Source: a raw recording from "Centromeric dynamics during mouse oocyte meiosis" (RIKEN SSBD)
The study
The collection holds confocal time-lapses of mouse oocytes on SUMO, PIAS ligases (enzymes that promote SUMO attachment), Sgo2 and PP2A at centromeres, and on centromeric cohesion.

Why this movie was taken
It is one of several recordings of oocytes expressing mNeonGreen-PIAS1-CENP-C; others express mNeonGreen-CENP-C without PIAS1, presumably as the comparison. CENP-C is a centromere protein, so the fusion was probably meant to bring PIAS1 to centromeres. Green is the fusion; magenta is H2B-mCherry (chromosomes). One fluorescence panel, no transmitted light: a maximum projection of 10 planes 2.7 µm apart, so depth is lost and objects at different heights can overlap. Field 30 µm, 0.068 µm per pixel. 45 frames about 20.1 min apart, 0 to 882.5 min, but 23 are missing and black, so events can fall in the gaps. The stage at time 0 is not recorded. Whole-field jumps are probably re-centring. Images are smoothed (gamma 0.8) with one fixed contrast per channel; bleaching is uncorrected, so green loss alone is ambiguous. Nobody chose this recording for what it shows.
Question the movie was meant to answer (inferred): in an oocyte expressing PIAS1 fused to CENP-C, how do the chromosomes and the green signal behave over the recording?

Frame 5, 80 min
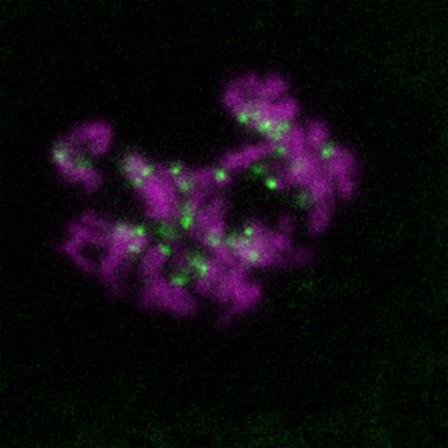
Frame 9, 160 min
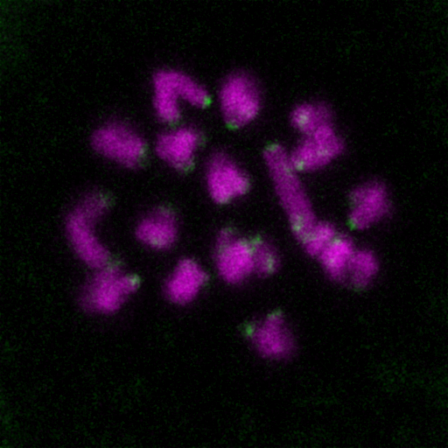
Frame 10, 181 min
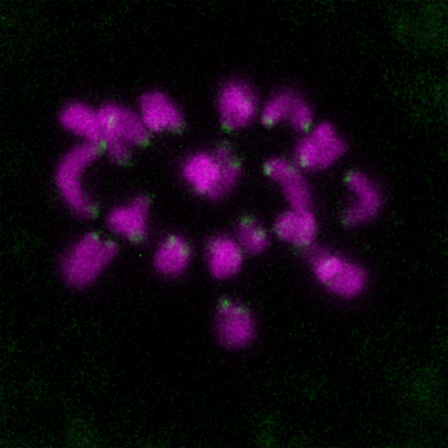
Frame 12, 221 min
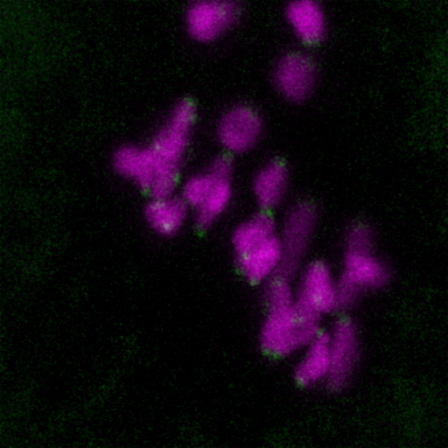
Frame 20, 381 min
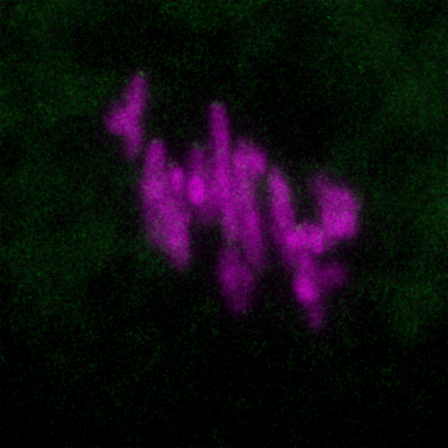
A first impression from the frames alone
PIAS1-CENP-C leaves centromeres while its cytoplasmic pool persists or grows. Seen: about 30 foci at 80 min keep half or less of their summed signal at 160 min, are faint at 301 min, barely detectable at 381 min and absent from 682 min. Over the same period the cytoplasmic haze does not fall and looks stronger at 421-521 min than at 181 min. H2B-mCherry stays bright, so the chromosomes remain in the imaged depth. Known: CENP-C is normally a stable centromere component, and companion recordings of CENP-C alone keep clear foci. Inference: the supply of fusion is not limiting and retention at centromeres fails. PIAS1 may drive its own eviction through local SUMOylation followed by SUMO-targeted removal, it may weaken CENP-C binding, or excess soluble fusion may compete poorly with endogenous CENP-C. The steepest loss falls between condensation and prometaphase, well before anaphase.

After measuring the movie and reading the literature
PIAS1-CENP-C fades from oocyte centromeres; CENP-C mostly stays
In three of three mouse oocytes, a centromere protein fused to a SUMO-attaching enzyme had almost gone from centromeres by the end of filming, early in two and mainly after the first division in one, while the same protein without the enzyme stayed visible in three of three; what causes the loss is untested.

The tests that would show a cause cannot be run here: there is no ligase-dead fusion, SUMO or proteasome inhibition, FRAP, or recorded laser dose and expression level. What follows is an observation with an open mechanism.

CENP-C normally anchors the kinetochore through division. In the main oocyte PIAS1-CENP-C does not stay. Spot contrast falls from 78 at 80 min to 11 at 421 min, where chromosome-free areas give 10, before chromosomes separate between 522 and 582 min. Integrated signal is 45% at 160 min and 6% at 301. The fall is exponential, half-time 70 min. H2B stays bright.

It repeats. By the end, 3 of 3 fusion oocytes keep 2-5% of their first post-condensation contrast and 3 of 3 CENP-C-only oocytes 29-56%. Timing does not repeat fully: at about +220 min the fusion oocytes keep 10%, 14% and 61%, the controls 71%, 86% and 103%. At +300 min the slow fusion oocyte, L2 (48%), is close to control L5 (56%). Early loss is thus 2 of 3; L2 loses the rest mainly around and after anaphase I.

Processing did not create this: CENP-C movies reduced to the main movie's amplitude, with added noise and black offset, still keep 63-97%. All are maximum projections sampled the same way. Bleaching alone would need higher dose in fusion oocytes, or refilling only in controls; controls do fade, and neither condition is recorded.

The reader's inference that supply is not limiting is only partly supported. Haze rises 3.4-fold in the main movie and 2.6-fold in L25, but falls with the foci to about 500 min in L2, and rises 1.9-fold in CENP-C-only L5. It excludes the spindle in both constructs, so it need not all be fusion. L2 carries most arm signal yet loses foci most slowly (half-time 262 min), opposite to simple dose-dependent self-eviction; this is one oocyte on another date and scale. Arm signal falls alike in L2 and CENP-C-only L16, so the difference lies at centromeres.

Nearest opened paper: PMC6981222, where SENP6 loss makes hyperSUMOylated CENP-C leave human centromeres without degradation. PMC5703878 shows RNF4 degrading PIAS1. Neither tethers PIAS1 or uses oocytes. My searches found no report of this fusion, but the source paper was not found and may show it.

Conclusion: fusion-associated loss from centromeres is real in the oocytes counted; weak holding with limited supply is favoured, self-eviction possible. Ligase-dead fusion at matched expression and dose, with unimaged siblings fixed at metaphase I, would decide.

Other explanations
Probabilities are for main cause; classes overlap. 
1. SUMO-driven self-eviction, about 20%. For: construct-associated loss; SENP6 depletion makes CENP-C leave human centromeres with total level kept. Against: the more-loaded L2 loses foci more slowly. Untested: ligase-dead, SUMO inhibition. 
2. Turnover of the whole fusion, e.g. RNF4-targeted PIAS1, about 25%, part of the best explanation. For: arms, haze and centromeres all fall in L2 to about 500 min. Against: haze rises in L22 and L25; arm signal falls just as much in CENP-C-only L16. 
3. Bleaching as main cause, about 10%. For: CENP-C-only foci also fade (29-56% left at the end), and cytoplasm can refill from outside the imaged volume while bound molecules bleach, so rising haze does not exclude it. Against: same-date, same-interval CENP-C-only movies keep far more. Equal dose is assumed; CENP-C might be refilled by synthesis. 
4. Haze not all fusion (autofluorescence, depth, position), about 50% as a contributor. For: excludes the spindle in CENP-C-only cells; rises 1.9-fold in L5. Against: L6 haze is flat; rise is larger in L22 (3.4-fold) and L25 (2.6-fold). 
5. Projection, clipping or display: CENP-C movies degraded to the main movie's amplitude, noise and a black offset up to 10 keep 63-97%, so these do not make the loss. 10 planes at 2.7 µm undersample spots in depth, adding scatter, equally in both constructs. 
6. Defocus or chromosome loss: unlikely, H2B bright.

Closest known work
Nearest: PMC6981222 (opened, passages): SENP6 loss in human cells hyperSUMOylates CENP-C and CENP-I, and CENP-C leaves the centromere while CENP-A and CENP-C total levels are kept. Same: CENP-C leaving a centromere in a SUMO-related setting. Differs: protease loss, dividing human cells, endogenous protein; here an expressed ligase fusion in oocytes, with no SUMO measurement. Left as new: only the observation that PIAS1-fused CENP-C is lost from oocyte centromeres (3 of 3) where CENP-C is not (0 of 3), if the unread source paper does not already show it. 
PMC6726658 (opened, passages): SENP6 knockdown depletes CENP-C and most CCAN from chromatin. Same differences. 
PMC5703878 (opened, passages): RNF4 targets SUMOylated PIAS1 for degradation; no centromere or oocyte. 
PMC10172491 (opened, passages): review; polySUMOylation drives centromere-complex turnover through p97. 
PMC13679647 (opened, passages): mNeonGreen-CENP-C from injected mRNA localises to kinetochores in mouse oocytes; supports the control; no PIAS1. 
PMC11496499 (opened, passages): Aurora-B SUMOylation in mouse oocytes; a different question. 
PMC10721191 (not opened, abstract): dynamic CENP-C in Drosophila oocyte prophase. 
PMC5222697 (not opened, abstract): GEI-17/PIAS auto-SUMOylates and works in worm oocyte meiosis.

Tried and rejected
Black clipping, noise and low amplitude as the cause: rejected, degraded CENP-C movies keep 63-97% under the same measure. Choice of reference frame: changes sizes, not the end-point separation. Defocus or missing chromosomes: unlikely, H2B stays bright. Saturation: 18 pixels at 80 min, none later in the main movie; L2 is more saturated early (303 pixels at 90 min, 13 at 181), which could hide some early loss. A special rapid loss between condensation and prometaphase: not supported in fractional terms in the main movie; L25 is faster early than later. Absolute haze comparison across movies by variance-mean slopes: too compromised by clipping and scaling to carry a claim. Arm signal as PIAS1-specific: rejected, L2 and L16 lose it alike. 'Foci always lost before anaphase I': rejected by L2. First fits used a wrong column and are discarded.

